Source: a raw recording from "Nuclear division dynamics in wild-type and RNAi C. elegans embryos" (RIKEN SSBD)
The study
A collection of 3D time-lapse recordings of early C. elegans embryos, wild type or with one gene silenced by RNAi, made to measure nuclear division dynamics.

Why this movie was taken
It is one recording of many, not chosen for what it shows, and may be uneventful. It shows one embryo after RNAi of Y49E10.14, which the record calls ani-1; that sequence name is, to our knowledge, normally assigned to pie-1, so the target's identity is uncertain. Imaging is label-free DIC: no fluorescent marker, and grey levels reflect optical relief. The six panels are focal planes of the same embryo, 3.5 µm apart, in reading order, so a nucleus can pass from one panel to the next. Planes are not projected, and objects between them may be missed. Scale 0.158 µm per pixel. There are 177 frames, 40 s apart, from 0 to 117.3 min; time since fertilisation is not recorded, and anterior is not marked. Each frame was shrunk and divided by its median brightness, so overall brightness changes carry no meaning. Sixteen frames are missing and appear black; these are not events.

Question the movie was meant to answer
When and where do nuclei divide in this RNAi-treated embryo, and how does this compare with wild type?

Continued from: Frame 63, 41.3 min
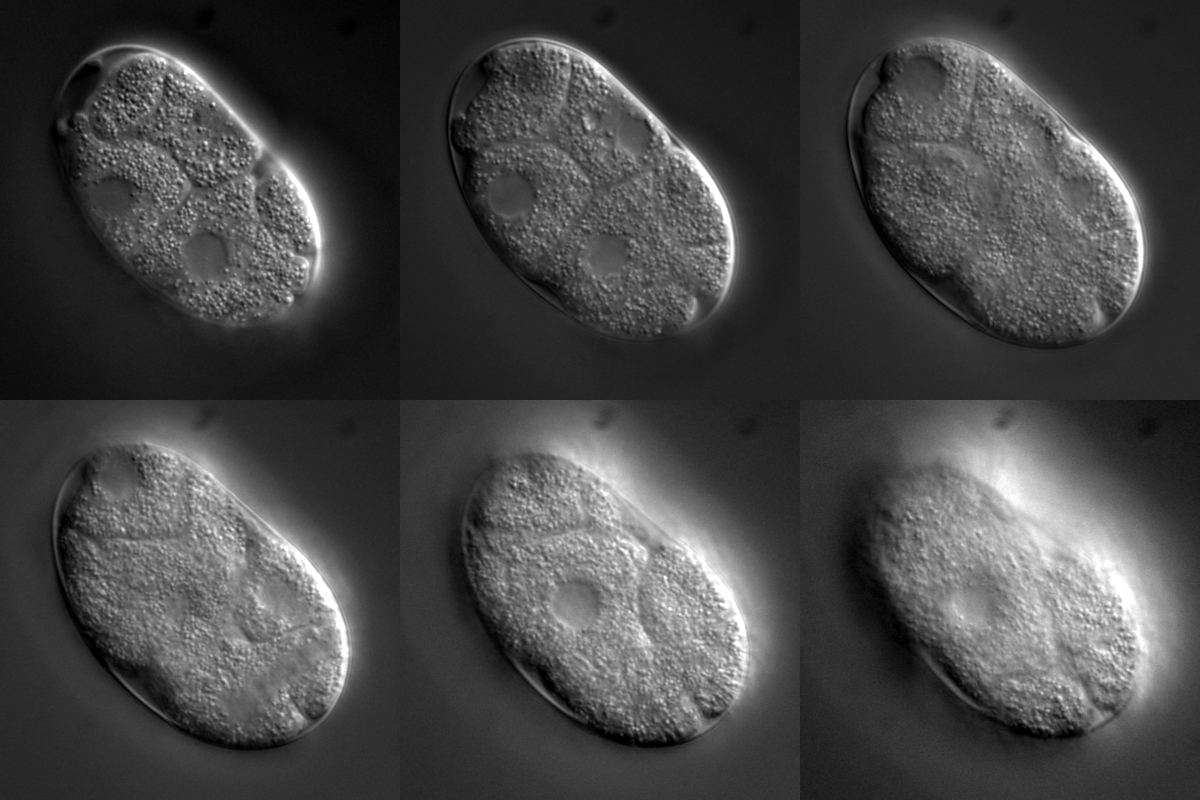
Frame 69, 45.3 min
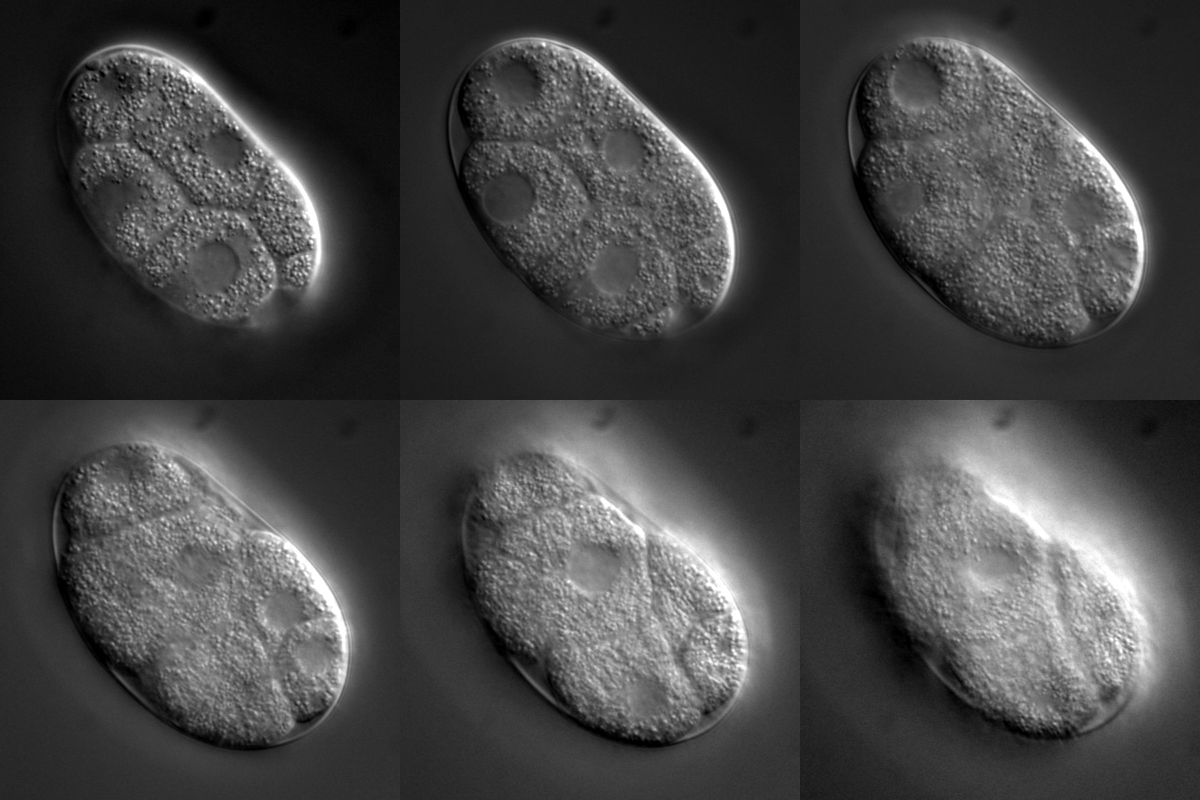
P2 has completed its division into C and P3, bringing the embryo to eight cells. The notch at P2's posterior surface was its furrow: the daughter boundary becomes clear in the deeper planes over 42.0–44 min. P3's nucleus is distinct by 42.7 min, next to E's, and C's deeper nucleus becomes distinct by about 45 min. The ventral, posterior daughter is visibly smaller, which fits P3 and supports the asymmetry suggested earlier. That makes strong polarity failure in P2 unlikely. One nucleus seen in each daughter argues against gross missegregation, but DIC cannot show whether P granules or PIE-1 went to P3.

E's nucleus has a clear edge by 42.0 min, so all eight cells can be assigned: four AB cells, MS, E, C and P3.

The AB nuclei stay large and intact, so those cells have not visibly entered mitosis. Neighbours flatten together, probably as cortices relax and contacts spread after division.

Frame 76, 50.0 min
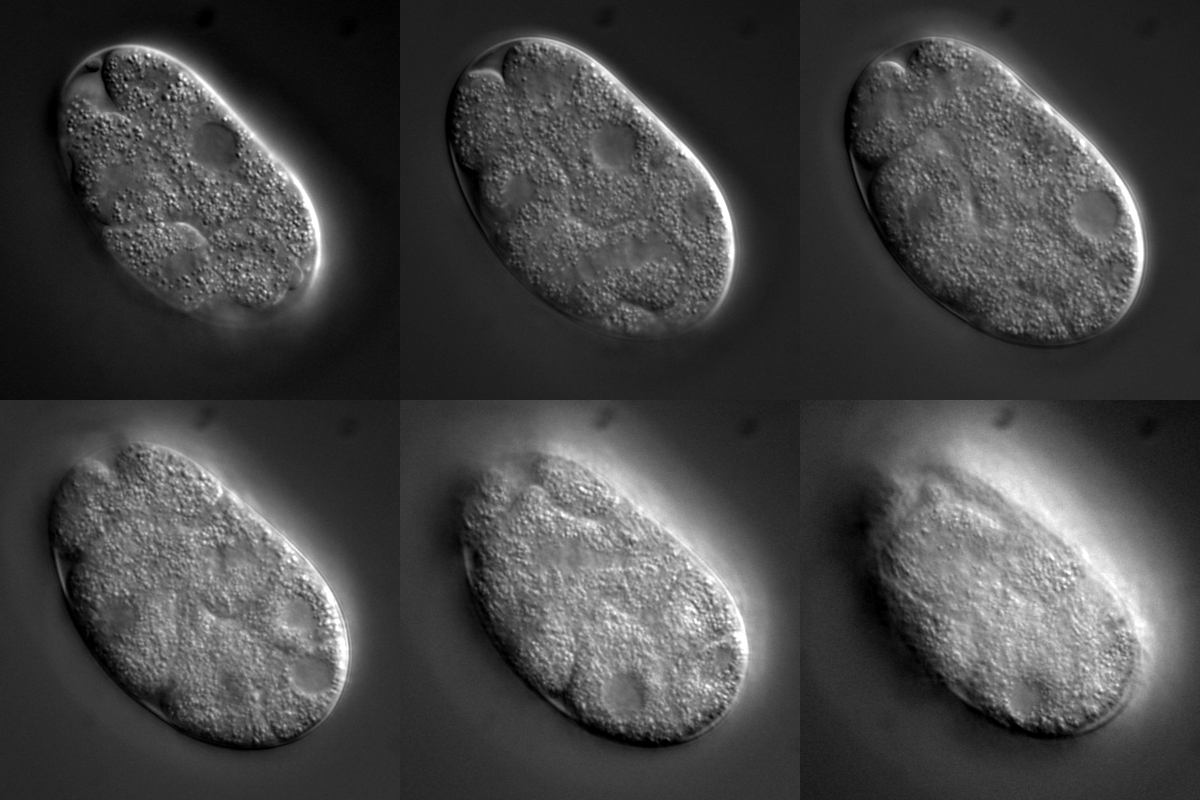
The four AB granddaughters are dividing nearly in synchrony, while MS, E, C and P3 stay in interphase. The AB nuclei begin to shrink and blur at about 46–46.7 min, the deepest among the first, and all have lost clear outlines by 48.7 min, leaving diffuse granule-poor zones, probably spindles. By 50.0 min a deep cleft splits the anterior AB cell through several planes, and new curved boundaries appear among the other AB cells. Cytokinesis is therefore under way, but I cannot confirm that all four divisions are complete or resolve their spindle axes.

Four nuclei remain crisp, and by position are probably MS, E, C and P3; MS's and E's have enlarged. This preserves AB's lead. AB-lineage anaphases fall near 20, 34 and roughly 49 min, so the rounds are about 13 and 15 min apart. Gradual lengthening fits wild type, where shared maternal regulators keep AB sisters in step. No nuclear or cytokinetic failure is evident.

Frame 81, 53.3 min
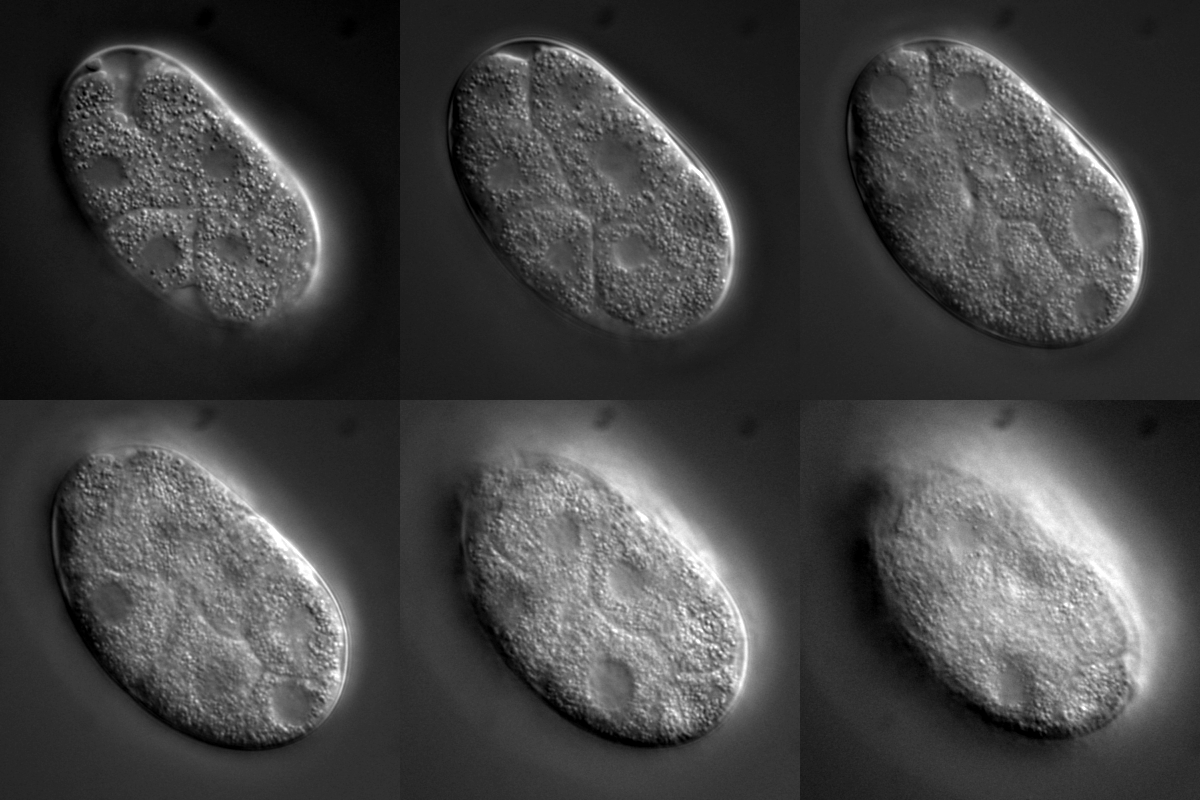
The AB lineage has completed its third round of division, giving eight AB cells and an embryo of about 12 cells, while MS and probably E are about to enter mitosis. At 50.7 min clefts cut between AB daughters at both the upper and deep surfaces, and over 51.3–53.3 min these become straight, closed boundaries. Small clear nuclei re-form over the same interval. By 53.3 min I can account for eight across the planes, including the anterior pair separated by the earlier cleft, which argues against cytokinesis failure or gross missegregation.

MS's nucleus, large and crisp until 52.0 min, is smaller and blurred at 53.3 min, and E's edge is softening, as expected when chromosomes condense before envelope breakdown. C and P3 keep distinct nuclei. AB, then the EMS daughters, then C and P3 is the wild-type order, probably reflecting inherited differences in cell-cycle regulators.

The new AB cells flatten together, closing the clefts as cortical tension presumably relaxes.

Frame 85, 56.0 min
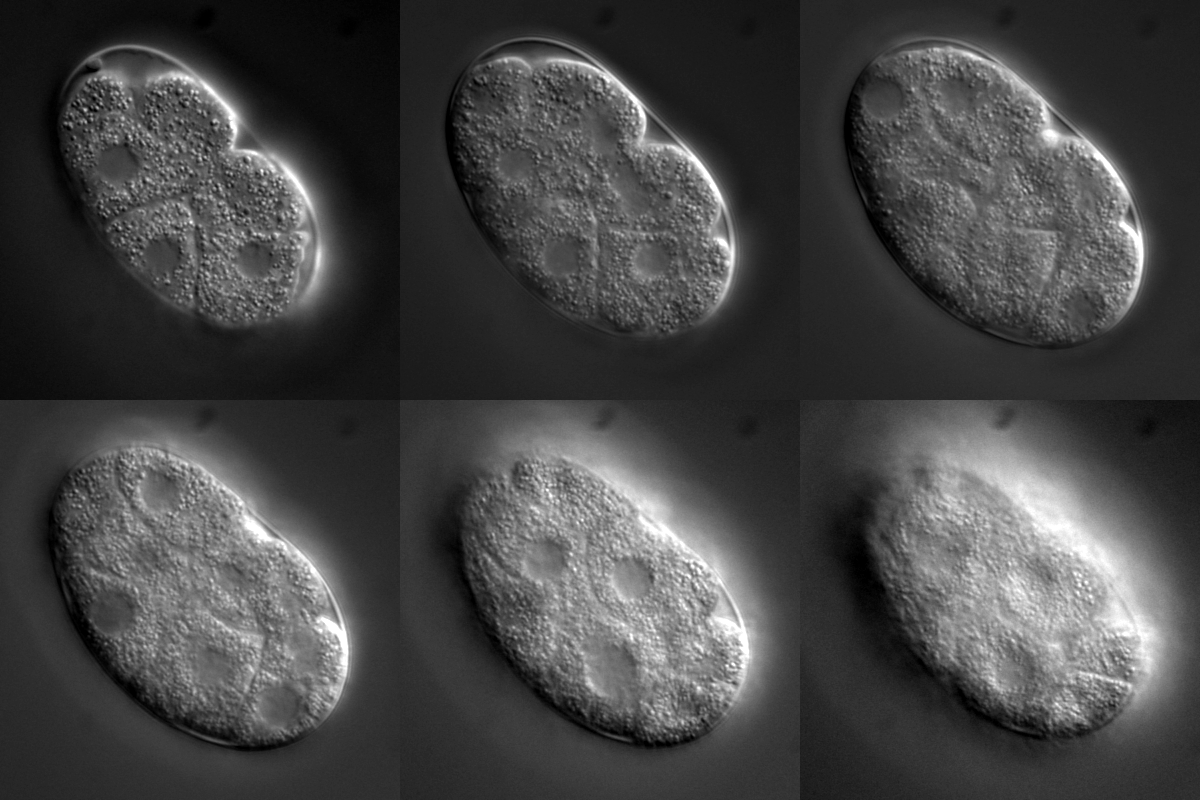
MS is dividing, and E follows within about a minute. MS's blurred nucleus gives way by 54.7 min to an elongated granule-poor zone, probably the spindle. A notch forms on its ventral flank at 54.7–55.3 min and cuts deeply through several planes by 56.0 min, roughly across the embryo's long axis, as expected for MSa anterior to MSp, although full closure is not yet visible. In wild type, Wnt/POP-1 asymmetry makes such sisters different.

E's nucleus loses its outline by about 54.7 min. By 55.3 min E holds a long granule-poor zone, probably an anaphase spindle, running along the posterior ventral side. At 56.0 min a second notch cuts in across this zone and a posterior lobe rounds up behind it, so this is probably E's furrow, separating Ea from Ep.

The AB nuclei enlarge and stay crisp, one anterior nucleus moving a plane deeper as anterior cells pull away from the shell, probably displaced by MS's lengthening. P3 and C remain in interphase, so the lineage order still looks normal.

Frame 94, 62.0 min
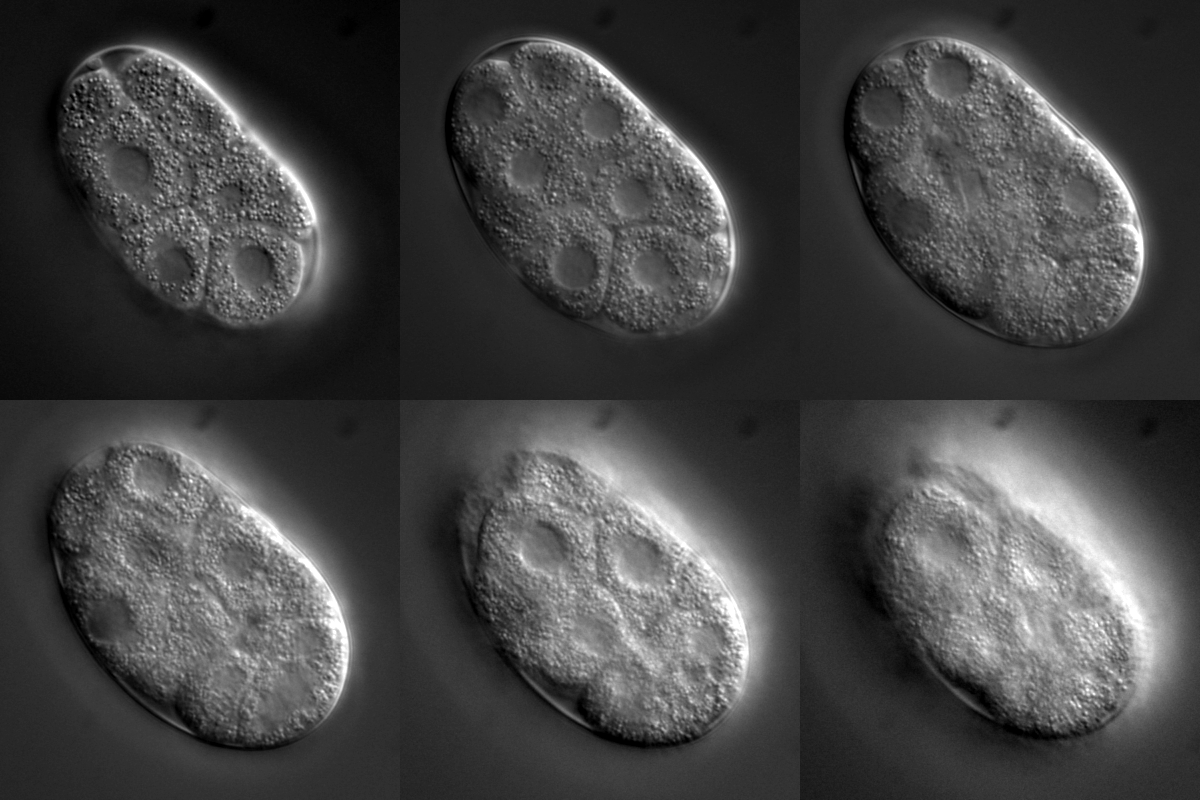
MS and E complete their divisions, C divides, and P3 enters mitosis behind it. By 57.3 min small round nuclei lie on either side of the anterior ventral cleft, as expected of MSa and MSp, and the cleft narrows and closes by 62.0 min. E's furrow becomes a boundary by about 57 min, with a nucleus re-forming on each side by 57.3–58.7 min: Ea anterior, and Ep behind it and slightly deeper. Both fit one nucleus per daughter.

C's large deep nucleus blurs at 57.3 min and is gone by 58.7 min. By 62.0 min a cleft cuts the posterior dorsal flank through the deeper planes, probably C's furrow, although closure is not evident. P3's nucleus persists at 58.7 min, then gives way by 62.0 min to a diffuse granule-poor zone. C before P3 fits wild type; the missing frames from 59.3 to 61.3 min prevent an exact lag.

The AB nuclei swell and remain crisp, so their next mitosis has not visibly begun. Anterior cells spread back against the shell, probably as contacts extend and cortical tension relaxes.

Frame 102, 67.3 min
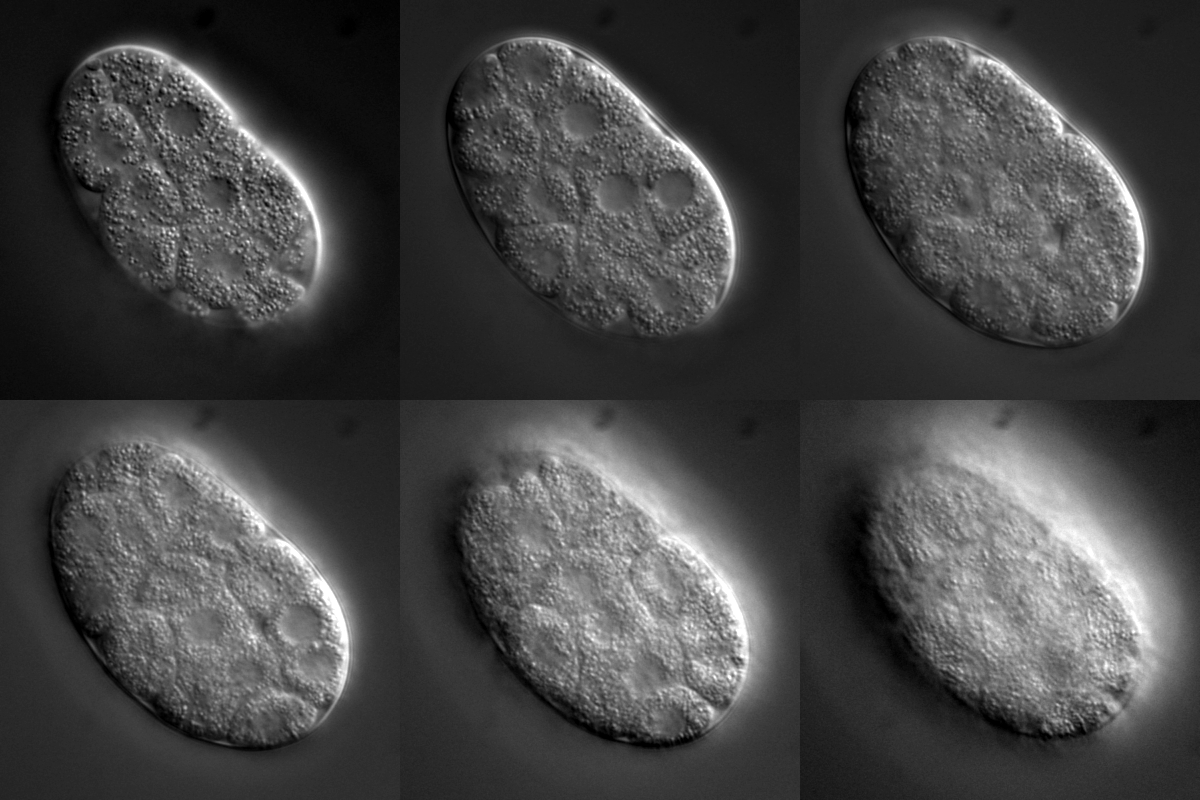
The eight AB cells enter mitosis together and are now in cytokinesis, the AB lineage's fourth round. Their large nuclei begin to shrink and blur by 64.0 min, including the deepest anterior one, and most have lost their outlines by 66.0 min. From 66.7 min clefts notch the dorsal flank and new curved boundaries appear among the AB cells, but I cannot count sixteen daughters. About 17 min separate this round from the last, so the cycle is still lengthening gradually, as in wild type.

P3 also divides. A notch cuts in at the posterior tip at 63.3 min and leads into a sharp boundary, with a nucleus on each side by about 66 min: a ventral one beside Ep, probably P4, and a more dorsal one, probably D. C's dorsal cleft largely closes.

The nuclei of MSa, MSp, Ea, Ep and probably C's daughters stay crisp, so those lineages remain in interphase, preserving the order. A shallow ventral dent appears between MSa and Ea, above MSp's nucleus. All three nuclei are intact, so mitotic rounding of these cells does not explain it; local cortical contraction or squeezing by neighbours could.

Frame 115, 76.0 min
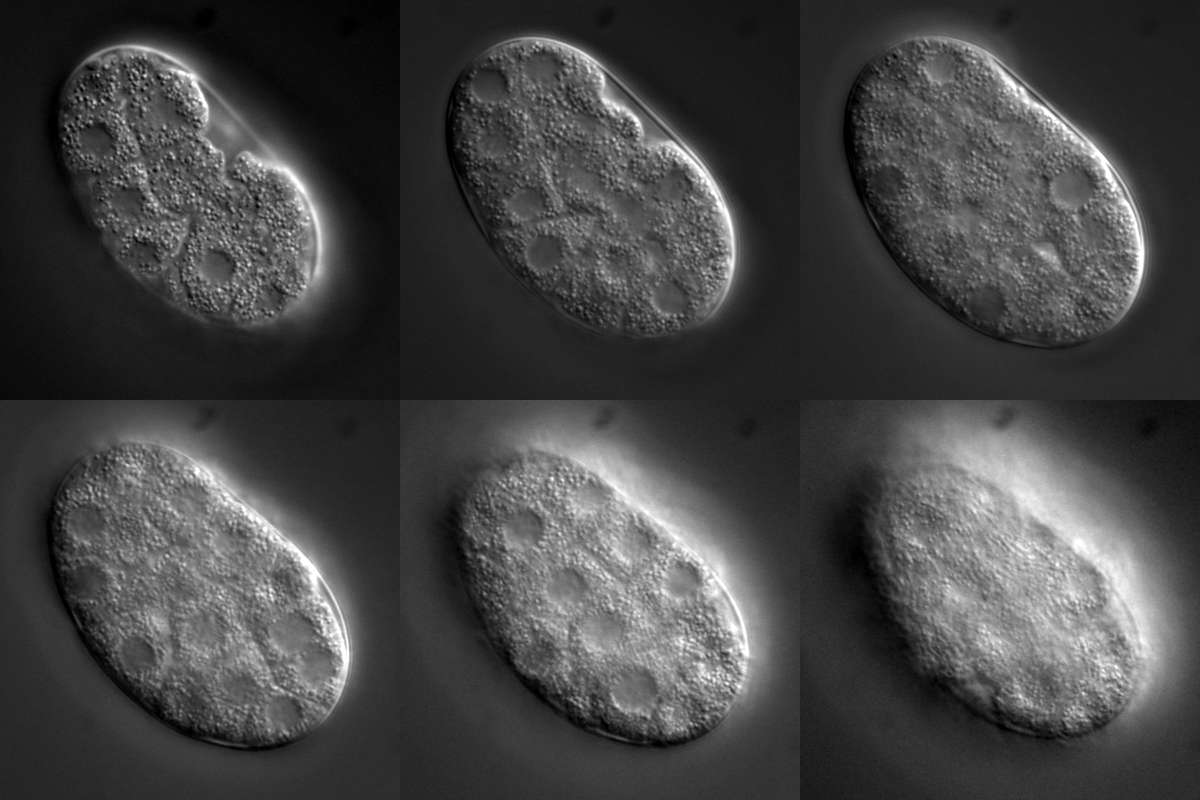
The AB lineage completes its fourth round, and MSa and MSp then enter mitosis. The AB clefts seen at 67.3 min give way to closed boundaries, with small nuclei re-forming by 70–72 min and sharper and larger by 76.0 min. Many AB nuclei now lie dorsally and anteriorly, but overlap between planes prevents a count of sixteen.

The ventral dent deepens from 68.7 min. It lies over MSp, whose nucleus sits under its floor while MSa and Ea bulge on either side, so the cell withdrawing from the shell is MSp rather than an E daughter. MSp's nucleus is still intact as the dent deepens, so contraction of its outer cortex, or its neighbours closing over it, could be responsible; mitotic rounding alone cannot start it.

MSa and MSp lose their nuclear outlines between 73.3 and 76.0 min, when MSp holds an elongated clear zone and the surfaces break into rounded lobes, suggesting anaphase and early furrows. That is about 20 min after MS divided, close to the 22–24 min reported for wild type (PMC4152275).

Ea's nucleus stays crisp but shifts about one plane, or 3.5 µm, deeper by 73 min. Wild-type E daughters delay division and ingress, but this shift alone does not establish gastrulation.

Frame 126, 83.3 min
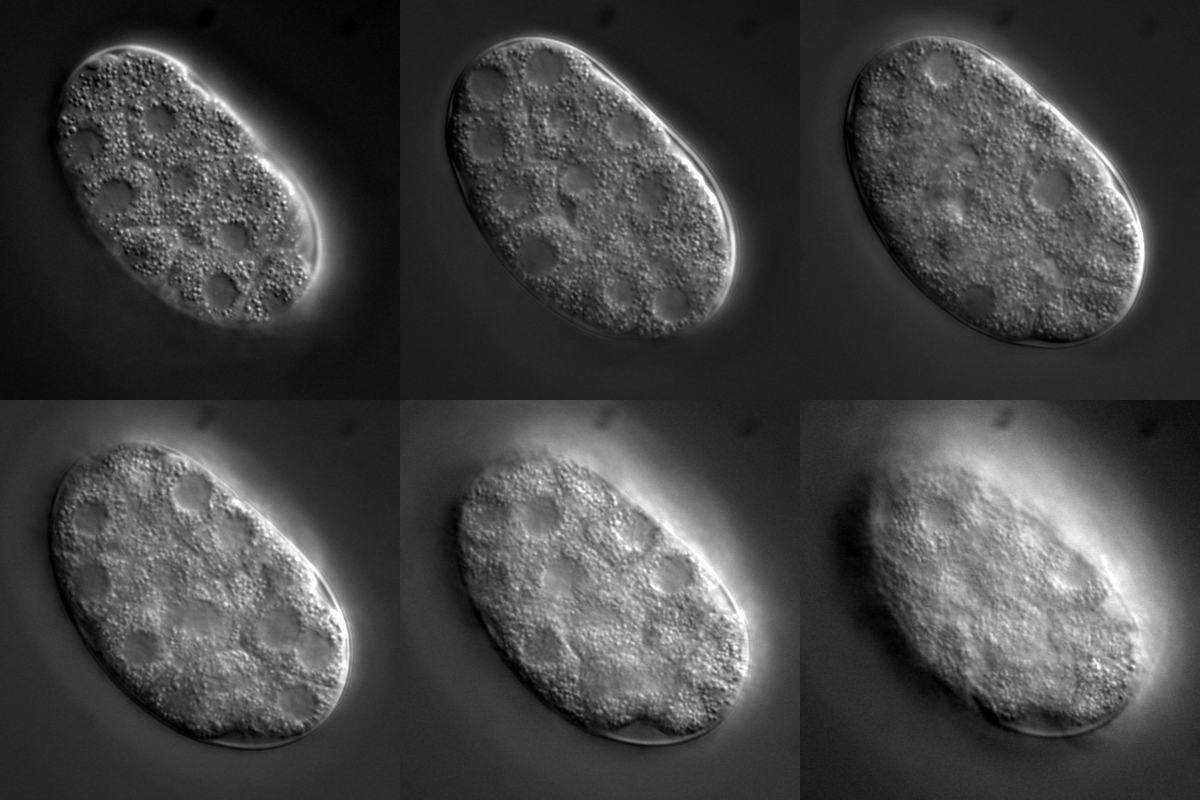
MSa and MSp complete their division, while the posterior dorsal cells, probably Ca and Cp, enter mitosis. The ventral lobes flatten over 77–80 min as the dent becomes much shallower, and round nuclei are distinct beneath that flank by 80–83 min, as expected of four MS granddaughters in interphase. In wild type this is about the 26-cell stage, when the E daughters begin to internalise (PMC3583717).

Two large, crisp nuclei deep on the posterior dorsal side persist to about 80 min, then blur into granule-poor zones by 83.3 min, the more posterior first. A notch nearby cuts the surface through several deeper planes, probably an early furrow or mitotic rounding. C divided about 21 min earlier, so this timing fits wild type.

Ea's nucleus stays intact and moves roughly 3 µm inward from the ventral shell, while Ep's, just posterior and deeper, is also intact. This fits the start of ingression, driven in wild type by apical myosin contraction, but neither cell's surface has visibly been covered. AB nuclei remain mostly large and clear, so their fifth round is not yet evident.

